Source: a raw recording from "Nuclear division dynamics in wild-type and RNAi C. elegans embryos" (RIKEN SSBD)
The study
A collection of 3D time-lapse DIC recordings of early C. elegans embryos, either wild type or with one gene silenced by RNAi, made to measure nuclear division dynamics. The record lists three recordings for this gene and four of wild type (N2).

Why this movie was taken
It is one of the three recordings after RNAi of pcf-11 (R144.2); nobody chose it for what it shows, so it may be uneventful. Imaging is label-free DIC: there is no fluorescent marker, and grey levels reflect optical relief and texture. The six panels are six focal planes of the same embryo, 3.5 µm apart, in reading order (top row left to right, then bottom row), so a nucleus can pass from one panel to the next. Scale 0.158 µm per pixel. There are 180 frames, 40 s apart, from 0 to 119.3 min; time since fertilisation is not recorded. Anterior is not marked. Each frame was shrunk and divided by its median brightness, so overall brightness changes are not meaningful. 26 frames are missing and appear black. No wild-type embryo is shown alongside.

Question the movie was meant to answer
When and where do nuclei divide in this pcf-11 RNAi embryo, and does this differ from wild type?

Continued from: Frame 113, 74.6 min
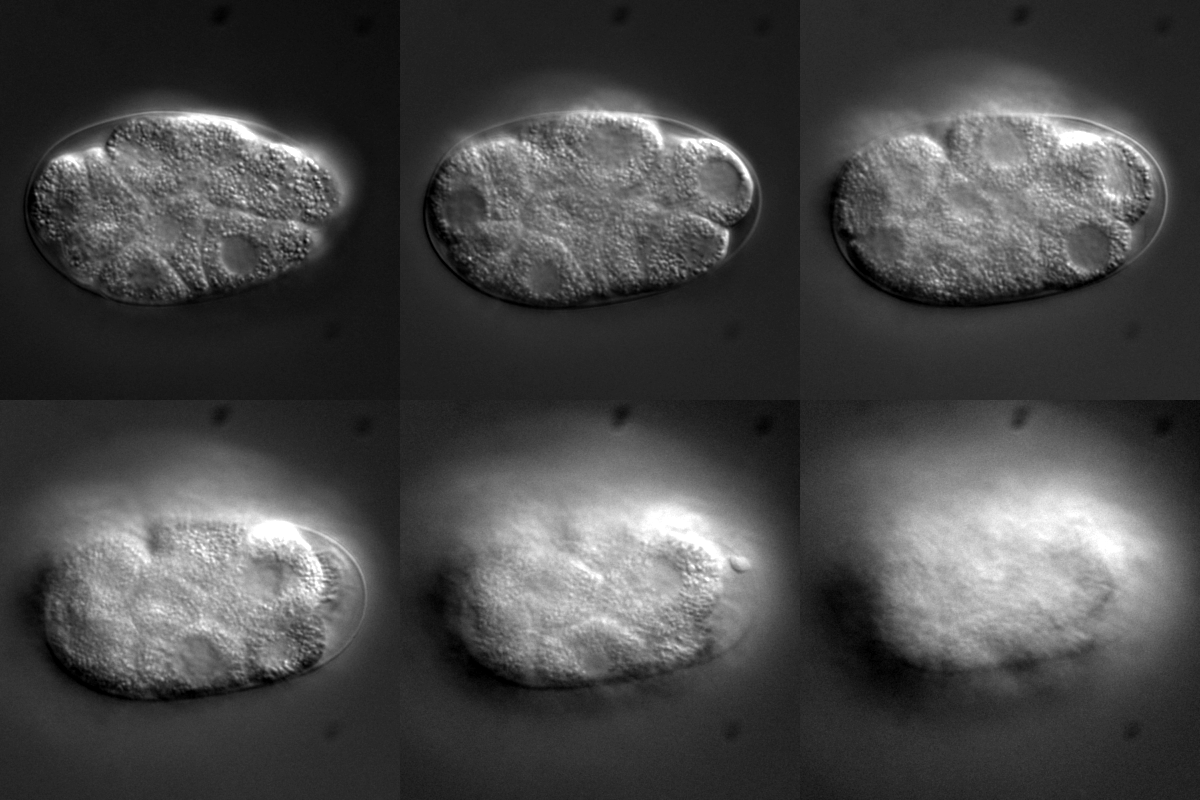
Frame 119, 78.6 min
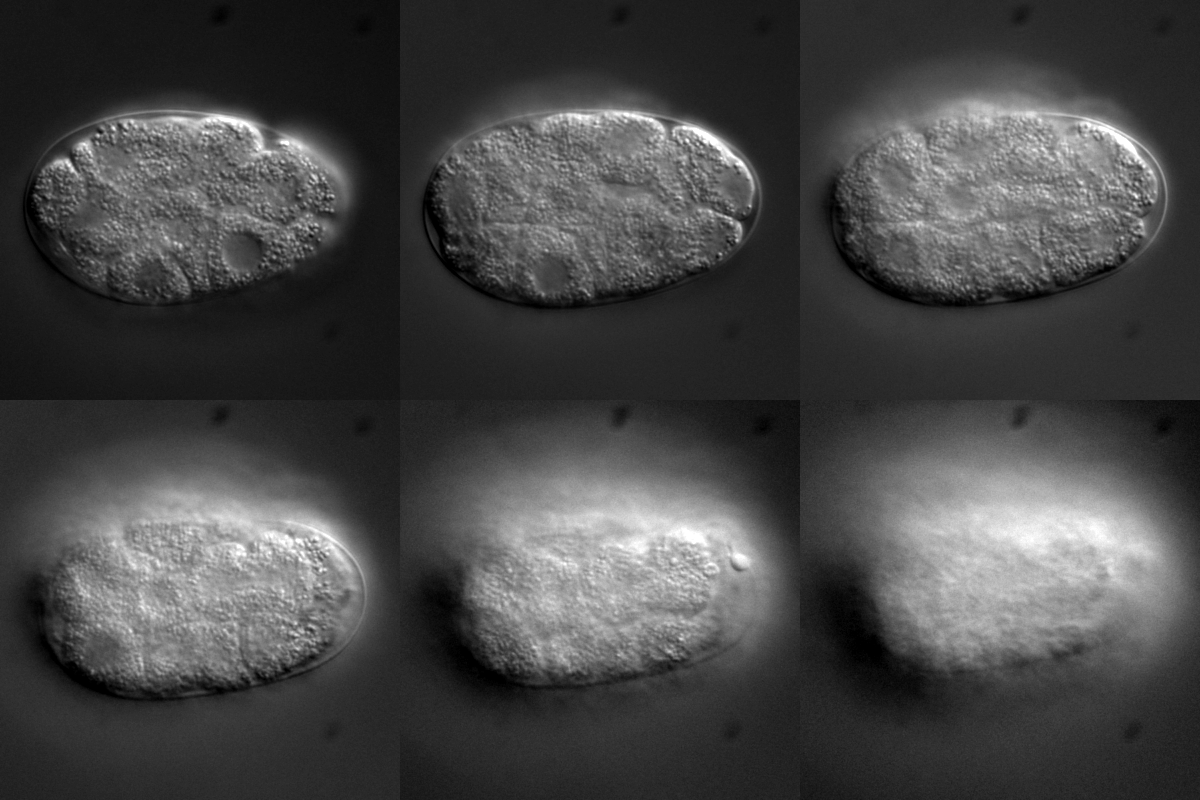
Several cells that I take to be AB descendants are entering mitosis within about 2–3 min of each other, while the ventral cells nearest the viewer stay in interphase. The large dorsal, anterior and deeper ventral nuclei keep recognisable outlines to about 76.0 min, but fade and are mostly lost by 78.0–78.6 min, which fits envelope breakdown. Around them the lobes elongate and press together: the anterior-dorsal clefts become shallower and anterior cells reach further toward the shell. Spindle elongation within confined cells probably drives this; daughter nuclei are not yet resolved.

P3 seems to join them. Its nucleus, sharp at the posterior pole until 76.0 min, elongates and loses contrast from 76.6 min, about 25 min after P2 divided, the slow pace expected of the germline. Ea and the likely MS daughter keep sharp nuclei, and Ep's, deeper and fainter, is still recognisable, so the endomesodermal cells remain out of step with AB.

Mitosis about 19 min after the last AB furrows (59.3 min) is only slightly longer than the preceding 17 min, so no clear delay is evident without a wild-type embryo.

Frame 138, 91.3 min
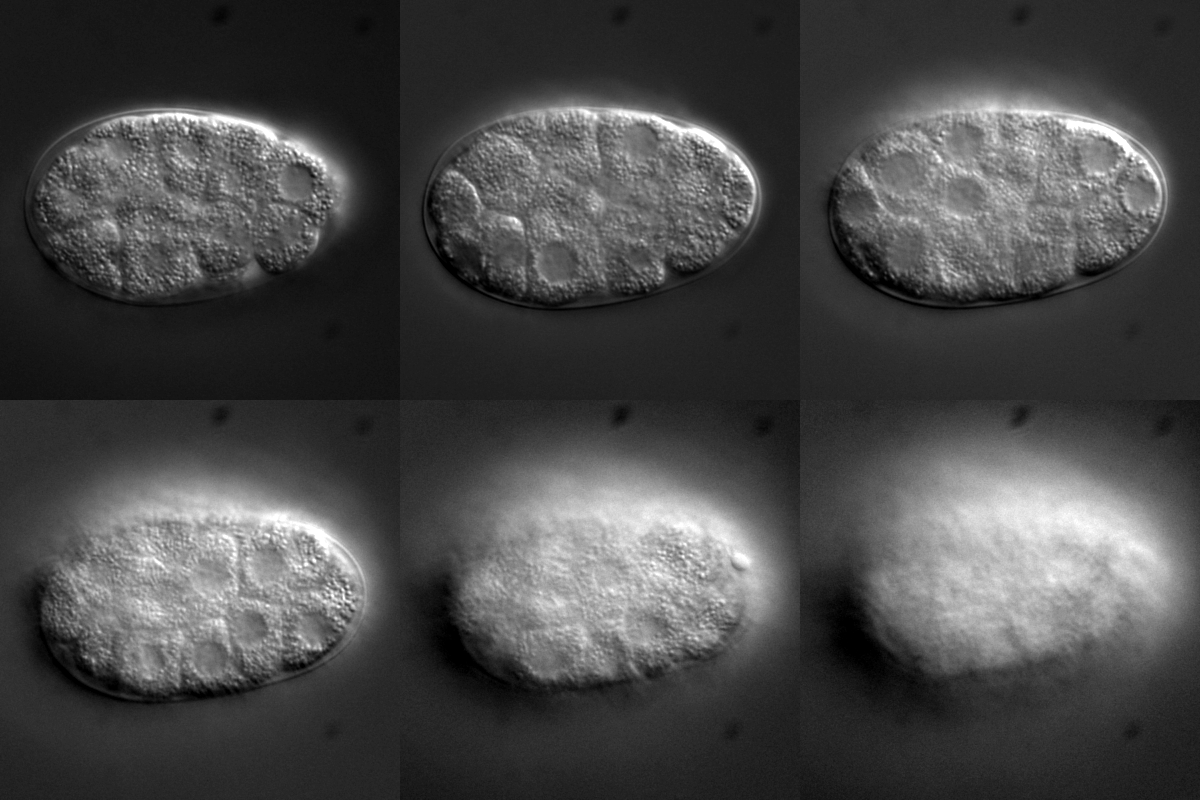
The AB-derived cells have completed the round of mitosis they were entering at 78.6 min and are back in interphase. By 82.6 min new straight boundaries divide the interior into smaller cells with faint nuclear areas, and by 87.3 min smooth nuclei are clear in several planes. They stay sharp in the middle planes at 91.3 min, consistent with envelope re-formation, import and probably DNA replication. Missing frames hide most furrows. At the posterior pole two small nucleated cells lie where P3 was by 82.0 min, so P3 has probably given P4 and D.

A smaller wave follows near the viewer. Two neighbouring shallow nuclei anterior to Ea, clear at 87.3 min, are lost by about 90.0 min, and by 91.3 min smaller rounded cells with a ventral cleft replace them. These are probably MSa and MSp, dividing about 22 min after MS's likely division, close to the 22–24 min known for them (PMC4152275).

Ea and Ep keep smooth nuclei throughout, so they now lag their MS cousins, as expected from the lengthened E-lineage cycle. No arrest or gross delay is evident; the Ea and Ep nuclei remain near the ventral surface.

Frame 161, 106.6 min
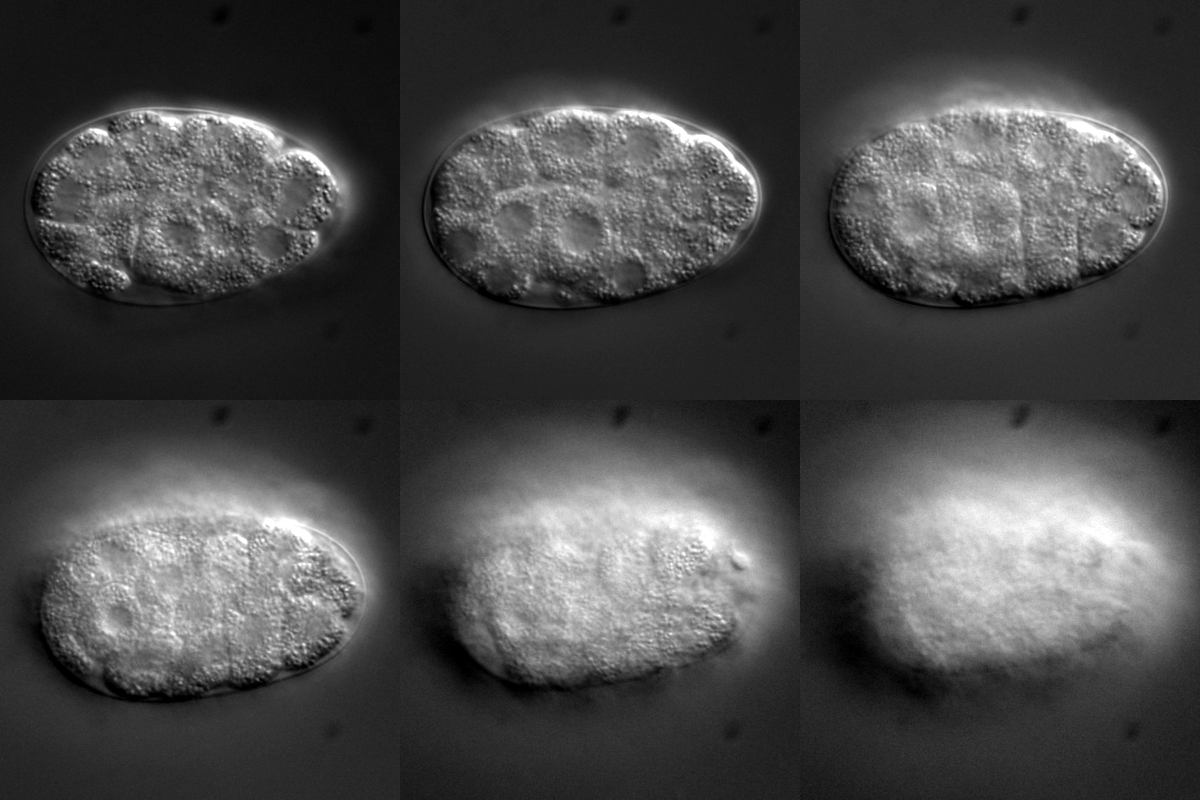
The embryo is probably gastrulating while its AB-derived cells enter another mitosis. Ea and Ep, with large smooth nuclei beside the ventral surface, begin to sink at about 94–97 min: Ea's nucleus moves roughly 4 µm inward by 106.6 min, with Ep's following by about 3 µm. From about 101 min a gap opens beneath them at the ventral shell, and by 106.6 min they lie under a continuous curved boundary of dorsal cells. In wild type, myosin-driven apical contraction of this pair and extension of its neighbours cause internalisation (PMC3583717), although dividing neighbours could also push. A small rounded posterior-ventral cell beside the gap could be P4.

In the middle planes, AB nuclei stay clear to about 98.6–101.3 min, then become vague or elongated by 104.0–106.6 min as the dorsal surface turns scalloped, fitting mitotic rounding or recent division. That is about 25 min after the previous AB mitosis, the expected lengthening.

The E pair's intact nuclei, some 38 min after E divided, and inward movement argue against severe loss of zygotic transcription. Gastrulation requires it (PMC4991786), and E daughters that fail to adopt gut fate tend to divide early and stay outside (PMC4152275).

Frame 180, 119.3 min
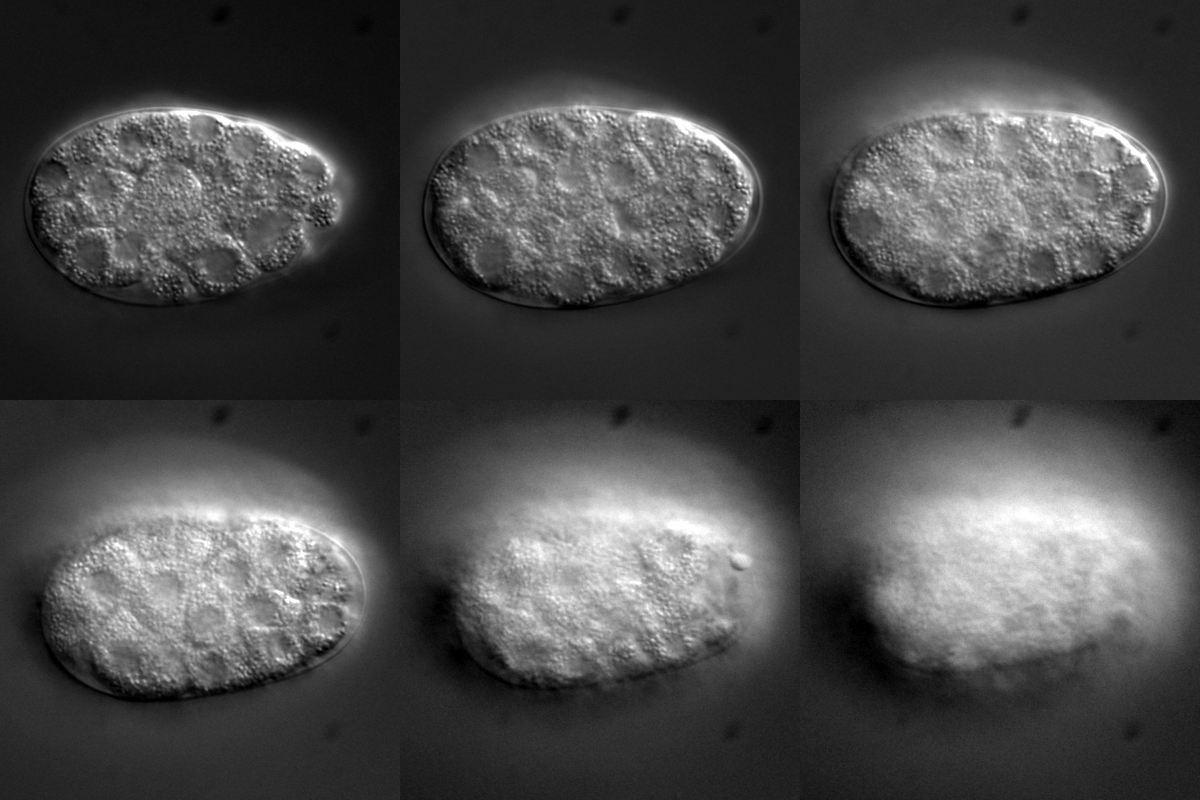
The AB-derived cells finish the mitosis they were entering and return to interphase. The scalloped anterior-dorsal surface breaks into smaller cells by 108.6–110.6 min, and by 117.3–119.3 min numerous smooth nuclei lie through the upper planes, as expected once envelopes re-form. A large anterior-ventral nucleus persists, so this wave is not universal.

Ea and Ep continue inward, Ea's nucleus by almost another 2 µm, and both nuclei stay smooth through 112.0 min. Ea's is lost by 113.3 min and Ep's between 114.6 and 116.0 min, leaving rounded granular cells. Envelope breakdown after internalisation is the wild-type order, and about 45–47 min after E's division it is near the 40–42 min cycle known for this pair (PMC4152275). Daughters are unresolved, and the nuclei may have sunk or been displaced. The ventral cleft deepens until 113.3 min, then closes by 117.3 min as nucleated cells line that side. Neighbours probably spread over the ingression site, although mitotic relaxation could also close it.

At recording's end, division and probable gastrulation continue without obvious arrest. Weak or late knockdown, or sufficient maternal product, could explain this; subtle timing defects need wild-type comparison.

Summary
The embryo divides a large yolky cell without growth, using cortical polarity to place spindles and lineage-specific cycles to order mitoses. In the zygote, pseudocleavage relaxed and the pronuclei met posteriorly by 4.0 min, then centred. First cytokinesis (about 10.7–12.7 min) made a larger AB and smaller P1. AB furrowed at 26.7 min and P1 by 29.3 min. ABa and ABp followed together at about 42–44 min, as the embryo probably rolled about its long axis. P2 pinched off a small P3 at about 51–52 min; EMS's division was not seen. Further AB rounds began near 59 and 78 min, then at about 104–106 min. Between them, the likely E cell divided at 67–69 min, C at about 71–73 min, P3 probably near 79 min, and the likely MSa and MSp near 90 min. Nuclei repeatedly lost their outlines at mitosis, then re-formed and swelled, while cells rounded and re-adhered. Ea and Ep moved inward from about 94–97 min, and the ventral cleft beside them closed by 117.3 min, suggesting gastrulation. At 119.3 min many interphase nuclei were present, with no obvious arrest.

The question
Largely answered for the early divisions. The zygote cleaves asymmetrically (10.7–12.7 min). AB divides obliquely about 2.7 min before P1, and ABa and ABp divide nearly together (41.3–44.0 min). Two wild-type recordings from the same collection show the same AB–P1 lag (about 2.7 min) and a similar AB-to-ABa interval (about 15–16 min, against 15 min here). From zygote to AB furrow takes about 14–15 min in them and about 16 min here. E divides about 41 min after AB here and about 39 min in one wild type, also before C. These differences of 1–2 min approach the 40 s sampling and could reflect temperature, which is not recorded. Later AB intervals (about 17, 19 and 25 min) rest partly on fading nuclei. EMS is unresolved, and MS, D and P4 are provisional because of deep-plane blur, crowding and missing frames. No difference from wild type is established; one embryo without evidence of knockdown cannot exclude a small delay.

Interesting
1. Ea and Ep move inward from about 94–97 min with intact nuclei and lose them only at 112–116 min, a cycle of about 45–47 min, whereas the likely MS daughters last about 22 min. Other embryos show 40–42 and 22–24 min (PMC4152275). Because gastrulation needs zygotic transcription (PMC4991786), this argues against a severe block, so knockdown may be weak or maternal PCF-11 sufficient. Confidence is moderate. An end-1 or elt-2 reporter with lineage tracing, plus measurement of PCF-11 and transcription termination, would test it.

2. One daughter of each ABa and ABp pair lies anterior to its sister by 48.0 min, after a probable roll. The skew is fairly certain; normal handedness depends on which way EMS faces. Chiral cortical flow could cause it (PMC7394549), or shell confinement could contribute. Fluorescent myosin and uncompressed mounting would distinguish these.

3. A small round body lies between the cells and the anterior shell at 68.0 and 119.3 min in the same plane, and a similar one sits in the anterior gap at 26.0–26.7 min. It is probably a polar body attached to the shell, which would support the axis assignment. It might also have tethered AB's pointed tip at 18.0 min, though that is speculative. Histone and membrane markers, and cutting any tether, would test both ideas.

